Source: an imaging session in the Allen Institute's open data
# A rewarded neuron in motor cortex bursts with the partners it already had

A thirsty mouse could earn water by raising the activity of one neuron in its motor cortex. That neuron did not act alone. Before the task began, its activity already rose and fell with that of eight other cells in view. Over the next 28 minutes, as the task was made harder four times, its bursts became stronger, and so did those of half these partners.

The bursts never became a prompt answer to the tone that started each trial. They came irregularly, about every ten seconds, and an attempt was typically followed by a lull, whether or not any water arrived. Partway through the session, one member of the group that had always been active began to fall silent for seconds at a time.

All of this comes from 33 hand-picked cells in one session in one mouse. The mechanisms offered are interpretations, since no connection was measured or manipulated.

## The circuit and the task

Layer 2/3 of motor cortex is a recurrent network that combines input from other cortical areas and the thalamus and passes it to the deeper output layers. A brain-computer interface gives one of its cells, the conditioned neuron, a direct effect on the world. The animal is never shown which cell counts. In a published version of this task, mice raised that cell's activity within minutes, most other cells changed little, and local connectivity was altered (Daie and colleagues, 2026, preprint).

Here, calcium signals were imaged 58 times a second, 150 micrometres deep in the primary motor cortex of a four-month-old female. The mouse carried the gene-editing enzyme Cas9, but the records name no edited gene, calcium indicator or labelled cell type. They do not give her previous training either.

After about 100 seconds of rest came 158 trials. Each began with a tone and a water spout 7 millimetres from its goal. The brighter the conditioned neuron, the faster the spout approached. If it arrived within ten seconds, a lick released water, and the next tone followed about four seconds later, once the neuron had been briefly quiet. The mouse succeeded on 133 trials. The gain, meaning spout speed for a given signal, was cut in steps to 39% of its starting value.

Activity below is given as percent above each cell's baseline fluorescence.

## Slow bursts and brief flashes share the same patch of cortex

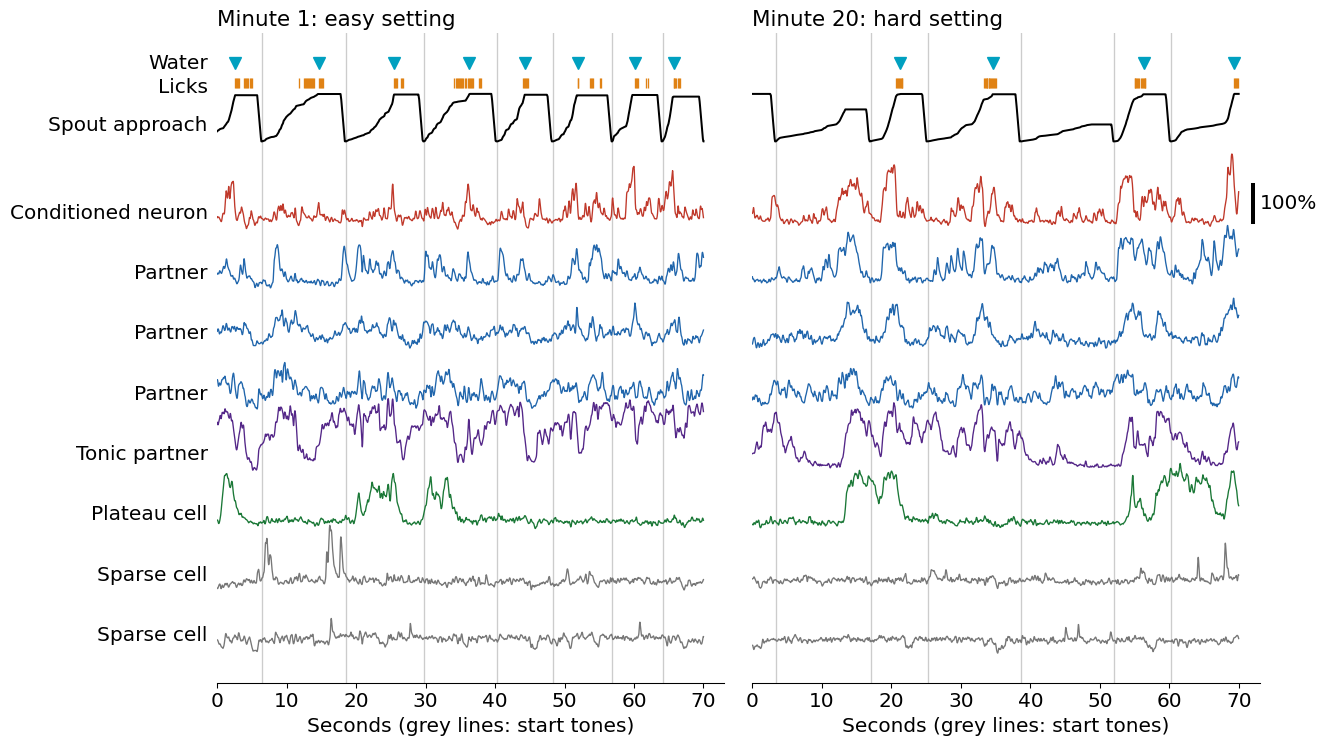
The conditioned neuron produced 137 sustained bursts, defined as more than a second spent over 60% above baseline. The median burst lasted 2.1 seconds, and the median interval from one onset to the next was 10.4 seconds. Such a burst occurred in the three seconds before 108 of the 133 rewards, about twice as often as at random times. In a typical successful trial the spout covered 4.6 of its 7 millimetres within its fastest two seconds.

Twelve other cells behaved very differently. They were nearly flat except for isolated flashes about 0.2 seconds wide. A typical one gave 1.6 large flashes a minute, with a range across cells of 0.8 to 3.6. Because the indicator could rise and fall this quickly, the two-second bursts probably reflect sustained firing and not a lingering optical signal.

Away from licking, the sparse cells flashed half as often during the conditioned neuron's bursts as between them: 0.9 against 1.9 times a minute (p < 0.001 against shifted timing). A burst was therefore not a general excitation of the tissue. The bursting cells may be inhibitory themselves or recruit inhibitory neurons that hold the others down, or the two sets may be driven by opposite behavioural states.

## The group existed before the task began

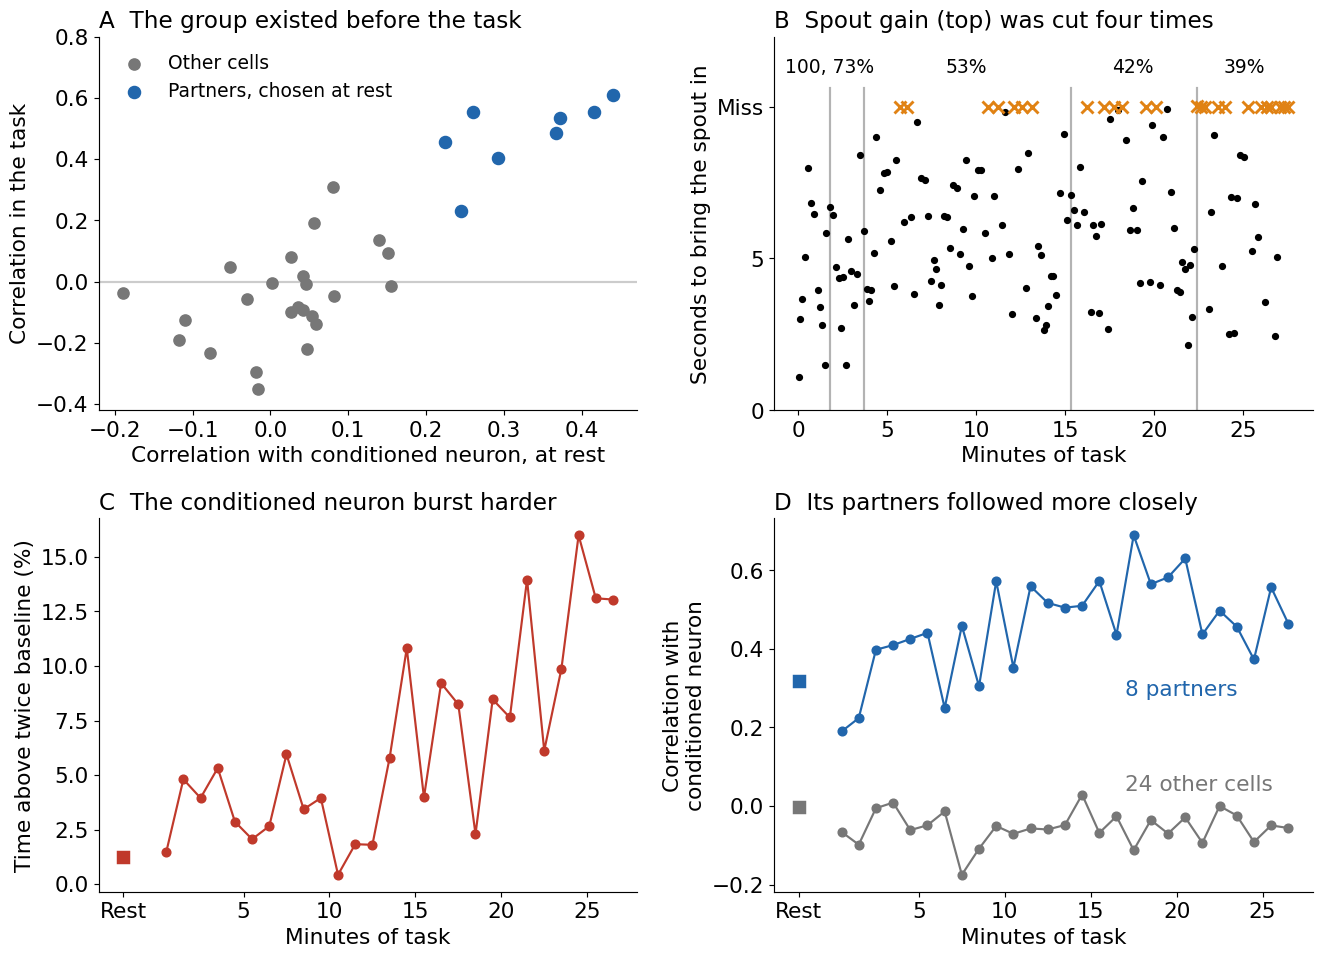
At rest, eight of the other 32 cells fluctuated with the conditioned neuron, with correlations of 0.22 to 0.44. These are called its partners here, though training on earlier days could have shaped the tie. Resting correlation predicted closely how each cell would relate to the conditioned neuron during the task (r = 0.85 across cells; panel A). The seven cells most closely tied to it in the task were all resting partners.

Away from licking, the partners' task correlation with the conditioned neuron averaged 0.48, against −0.05 for the other 24 cells. Chance correlations between time-shifted traces stayed below 0.1. A weighted sum of the partners, fixed using the rest period alone, accounted for 31%, 61% and 51% of the conditioned neuron's moment-to-moment variance in successive thirds of the task.

Background glow does not explain this. The sparse cells did not brighten during bursts, and discounting their common signal left the partner correlation at 0.48. The correlation was still 0.40 in stretches when the brain's measured position was steady. Nor were the partners copies of one cell, as each had activity of its own.

The group rose almost together. Three partners reached half their burst amplitude 0.12 to 0.14 seconds before the conditioned neuron, and one did so about 0.2 seconds after it. Over the whole recording, however, all eight matched it best with almost no delay. There is at most a loose order, and no sign that the rewarded cell leads.

Shared input, mutual excitation or both could bind such a group. A natural guess is that these cells take part in some movement or posture that the mouse could already produce. No record of body movement was available. The brain's estimated position changed slightly more often during high activity than low (64% against 55% of seconds), which is weak support for that guess.

## Bursts grew as the task hardened, but not enough to keep up

The first setting demanded no learning. Played through the same spout rule, the neuron's resting activity would have succeeded 99% of the time. The mouse won all 24 trials at the first two settings. As the gain fell, success dropped to 59 of 66 trials, then 34 of 40, and finally 16 of 28 (panel B). The last cut alone should have cost only about four percentage points, so tiredness or satiety may have contributed.

Meanwhile the conditioned neuron changed. It spent 1.2% of the rest period at more than twice its baseline brightness. In successive thirds of the task it spent 3.6%, 5.0% and 10.5% of the time there (panel C). Its mean activity rose from 31% in the first third to 43% in the last, while its floor stayed put, which argues against a simple drift in brightness. Its fluctuations also became more sustained. The correlation between its activity at one moment and a second later rose from 0.14 at rest to 0.49 in the last third. Of all 33 cells, its range of activity grew most steadily.

Some partners changed with it. In the moments before the first lick of a rewarded trial, the conditioned neuron averaged 66% early in the session and 109% late. Its closest partner, which had no control over the spout, went from 47% to 91%. Part of this is built in, because only stronger bursts can finish a harder trial. Still, four of the eight partners increased their rise before licking, while the other four did not. The partners' mean correlation with the conditioned neuron went from 0.32 at rest to 0.37, 0.54 and 0.50 across the thirds (panel D).

This is what would be expected if reward strengthened an existing pattern of activity, with part of the group carried along. It need not mean new synapses between these cells, since a stronger common input would also raise their correlation.

Several results limit the case for learning. The growth was poorly placed. Activity within trials rose only from 34% to 38%, whereas activity between trials rose from 28% to 51%, partly because winning bursts spilled past the finish. The mouse won 74% of trials at the two hardest settings, where its early activity would have won 57%, but that advantage is within sampling error. The tighter correlation also did not last into the final third when only moments of steady brain position were counted. The bursts clearly grew. Whether through learning or through more vigorous effort is open.

## The last attempt mattered more than the start tone

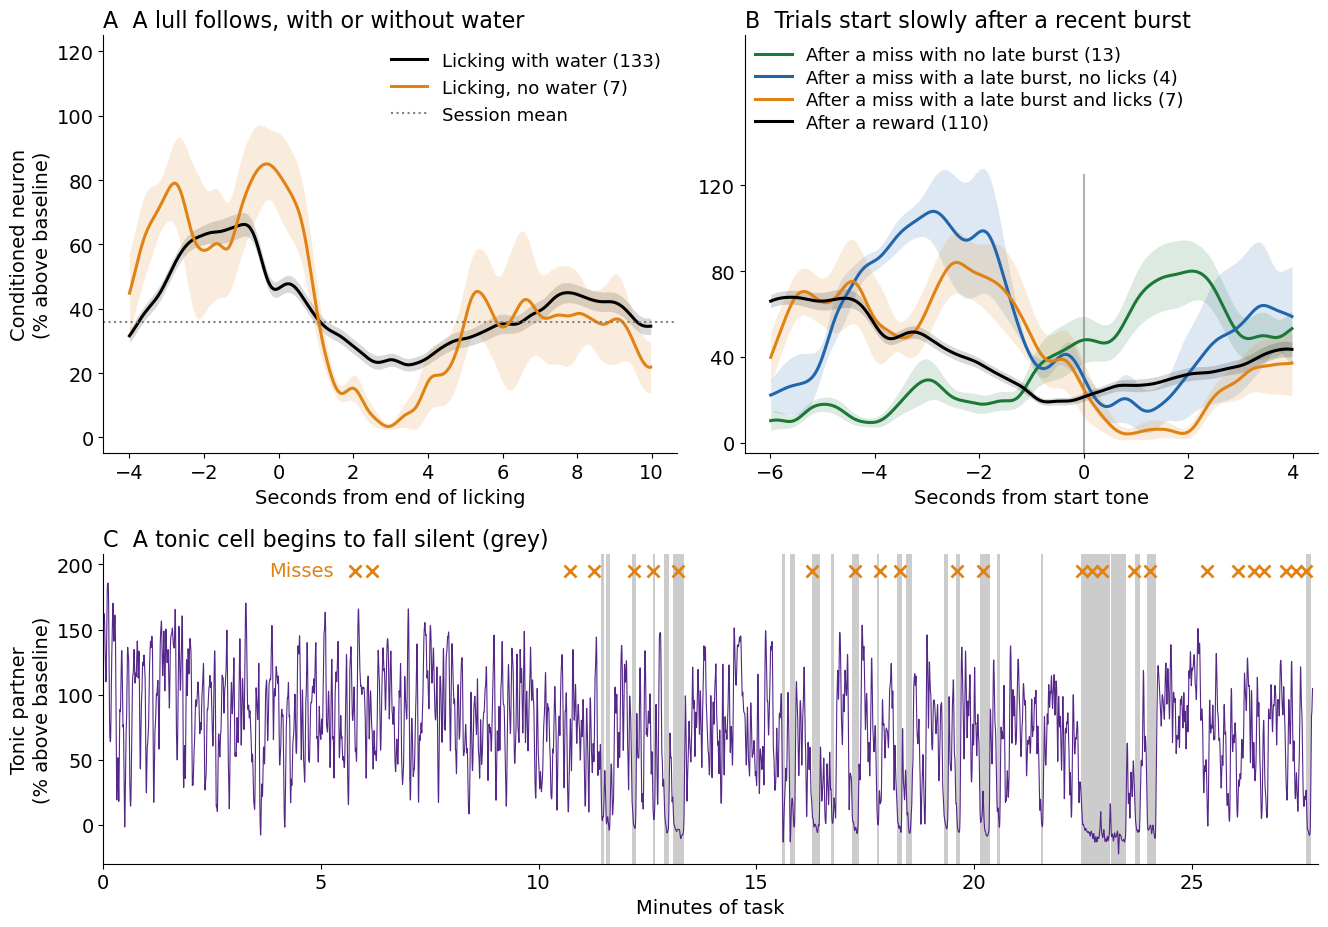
The conditioned neuron barely registered the tone. Its activity changed by one percentage point in the following 0.6 seconds, no more than chance, and the other cells' average changes were at most a few points. It was no more active during trials than between them (35% against 37%). From the 25th trial on, the mouse won 81% of trials. Trials started at random moments in the same activity would also have been won 81% of the time.

What did organise the neuron was the end of the previous attempt. About two to four seconds after a rewarded bout of licking it sank to 24%, against a session mean of 36%, and it took some six seconds to recover (panel A; shading shows standard errors). This was mainly a pause in bursting, since its usual level between bursts was 22%. The partners dipped as a group too. Both dips were deeper than chance (p < 0.001), and they outlasted the brain movement caused by licking.

Water was not needed. On seven missed trials a late burst brought the spout close enough for the mouse to lick it in vain. After these dry bouts the neuron fell even lower, to 8%. Whether licking was needed is unclear. Only about a dozen bursts came without it, and activity afterwards was not reliably higher than after the rest (about 37% against 30%). Licks also registered only when the tongue touched the spout.

The lull carried into the next trial (panel B). Once the task had become hard, activity in roughly the first two seconds after the tone averaged 28% following a reward. It averaged 6% following a miss with a late burst and licking, and 21% following the four misses with a late burst but no licking. Following the 13 misses with no late burst it averaged 68%. Those 13 trials lasted a median of 3.6 seconds, against 6.6 seconds for the 110 trials that followed a reward, although they were about as often won. The requirement for quiet before the tone lowers activity after rewards. It cannot explain the deepest lull, because it did not apply after misses.

The group thus seems to alternate between bursting and pausing, with a new burst more likely once it has been quiet for a while. The drive to the group may be withdrawn when the mouse finishes an attempt, or the cells and their inputs may need time to recover. Bursts and licking went together too closely here to tell these apart.

## An always-active partner began to fall silent

One partner was tonic. At rest it averaged 114% above the floor it later revealed, and never came down to that floor. For the first eleven minutes of the task it dipped only briefly. Then it began to switch off (panel C). It had 26 silences longer than three seconds, with a median length of 6.2 seconds. These filled none of the first third of the task, 16% of the second and 22% of the last. The longest lasted 40 seconds and, after a flicker, was followed by another of 22 seconds.

The cell had not simply faded or left the focal plane. Between silences it returned to more than 130% above baseline, the silences occurred at several measured focal depths, and the sparse cells did not dim with it.

While it was silent, the conditioned neuron was at burst level 8% of the time, against 30% otherwise. In the last two thirds of the session the mouse missed 15 of the 31 trials that overlapped a silence, but only 8 of the other 70 (p = 0.004 against shifted timing). Misses last longer, and counting only each trial's first four seconds narrows the gap to 38% against 17%. This cell was neither a gate nor a forecast. Eleven of the 14 trials that began during a silence were won, and most of the final run of misses came while it was active. No cell's activity before the tone reliably predicted a miss.

A second slow cell, not a partner at rest, switched between a flat baseline and plateaus. It made 89 of these, with a median length of 3 seconds and a longest of 21. It tended to join bursts about 0.2 seconds late, and its correlation with the conditioned neuron rose from 0.08 at rest to about 0.3 late in the task.

Mice are known to drift between engaged and disengaged states that track pupil size and movement (Hulsey and colleagues, 2024). The tonic cell may follow a state of this kind, such as alertness or a held posture, that lapses as the mouse tires or drinks its fill. Without pupil or body measurements this remains a guess.

## Licking pulled the neuron out from under its own readout

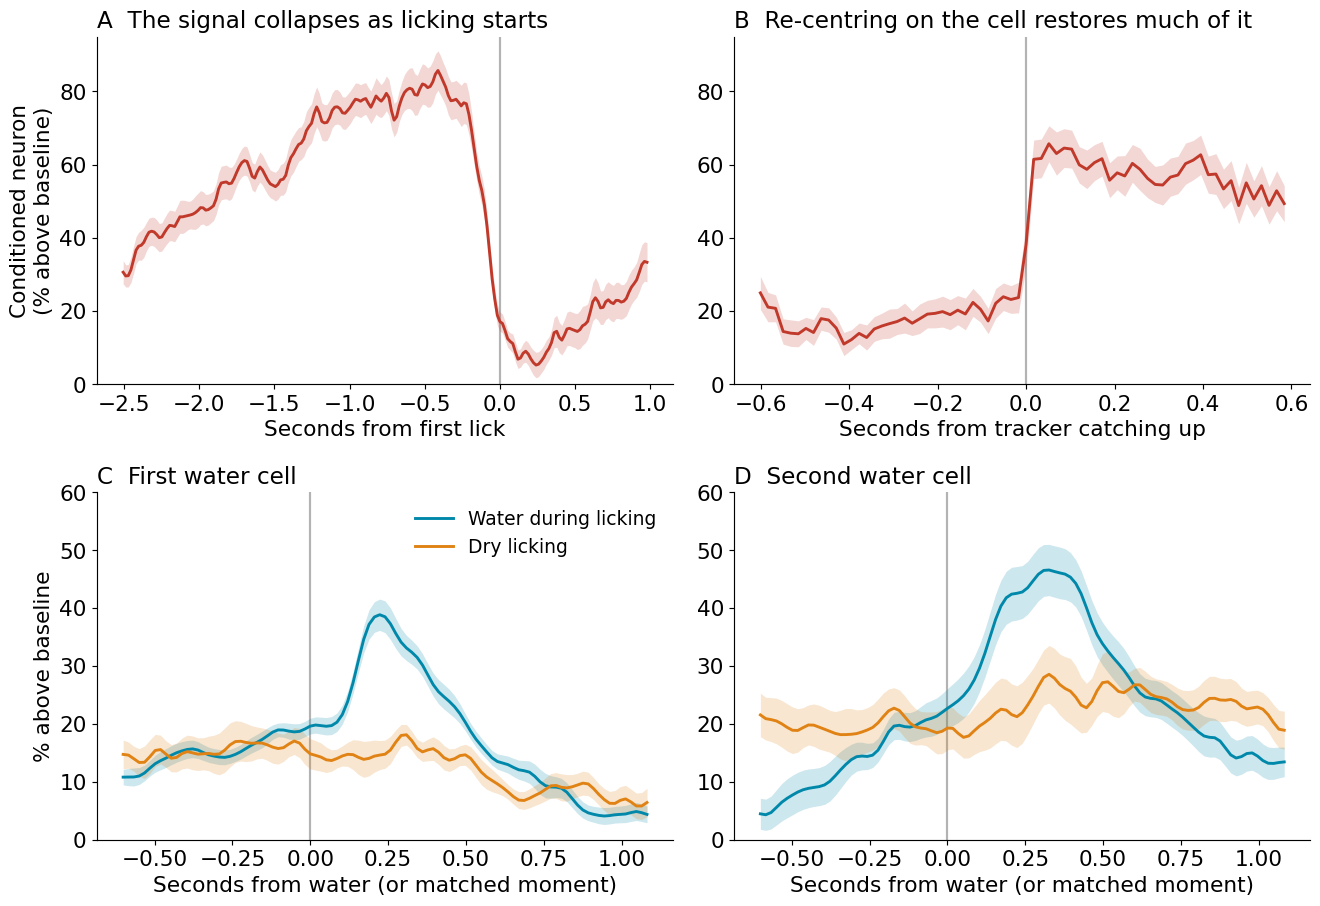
The most dramatic event in the conditioned neuron's trace was largely not neural. Across rewarded trials its signal fell from 95% to 24% as licking began. This looks like strong inhibition by the licking circuit. But sustained licking also displaced the brain, typically by about 8 micrometres, a good part of a cell body's width. The microscope re-centred its measuring windows only about once a second.

On 66 occasions when it caught up with such a shift, the neuron's signal leapt from about 22% to 63% within two frames (panel B). The neuron had been active all along, partly outside its window. The reverse happened when licking stopped and the brain slid back, producing a brief false dip in most cells. Some real suppression at lick onset may be hidden within these effects.

The artefact had consequences for the mouse, because the spout obeyed the measured signal. On 94 rewarded trials she began licking before the spout arrived, and it slowed from 2.7 to 0.9 millimetres a second. On the 47 worst stalled, water came at least 0.9 seconds after licking began, with the spout typically 0.8 millimetres short at the first lick. There the signal collapsed from 80% to 9% (panel A), and the spout slowed to 0.5 millimetres a second. By reaching early, she held up her own reward.

## Two quiet cells marked the arrival of water

Those stalled trials separate licking from reward, because the tongue was already working and the brain already displaced when water came. Two of the sparse cells, neither of them a partner, responded at that moment (panels C and D). One rose on 44 of the 47 trials and peaked 0.24 seconds after water, 23 points above its preceding level. The other, already climbing beforehand, rose on 41 trials and peaked at 0.31 seconds, 32 points up, about 25 of them gained after delivery. Both responses had fallen by half within about 0.55 seconds of delivery.

Neither cell responded comparably at the matching point near the end of 17 dry licking bouts from across the session (p < 0.001 for each), and both responses persisted on trials with no re-centring of the image. Neither habituated appreciably. The first went from 18 to 14 points between the first and last thirds of the rewards, and the second grew from 18 to 34. The conditioned neuron showed no rise to water on the stalled trials.

These cells could be reporting water on the tongue, the click of the valve, a change in mouth movement or reward as such. Whichever it is, the delivery registered in this patch of cortex within a quarter of a second, most clearly in cells outside the group that had earned it.

## What the session suggests

The interface was wired to one neuron, but the mouse seems to have worked it through a pattern that its cortex already had. That pattern grew stronger over half an hour, coming in bursts and pauses that owed little to the start tone. Most of the other cells stayed out of it, and the sparse ones became quieter when it was on. If this holds more widely, a neuron's resting partners should help predict which other cells will change when it is rewarded, although here only half of them did.

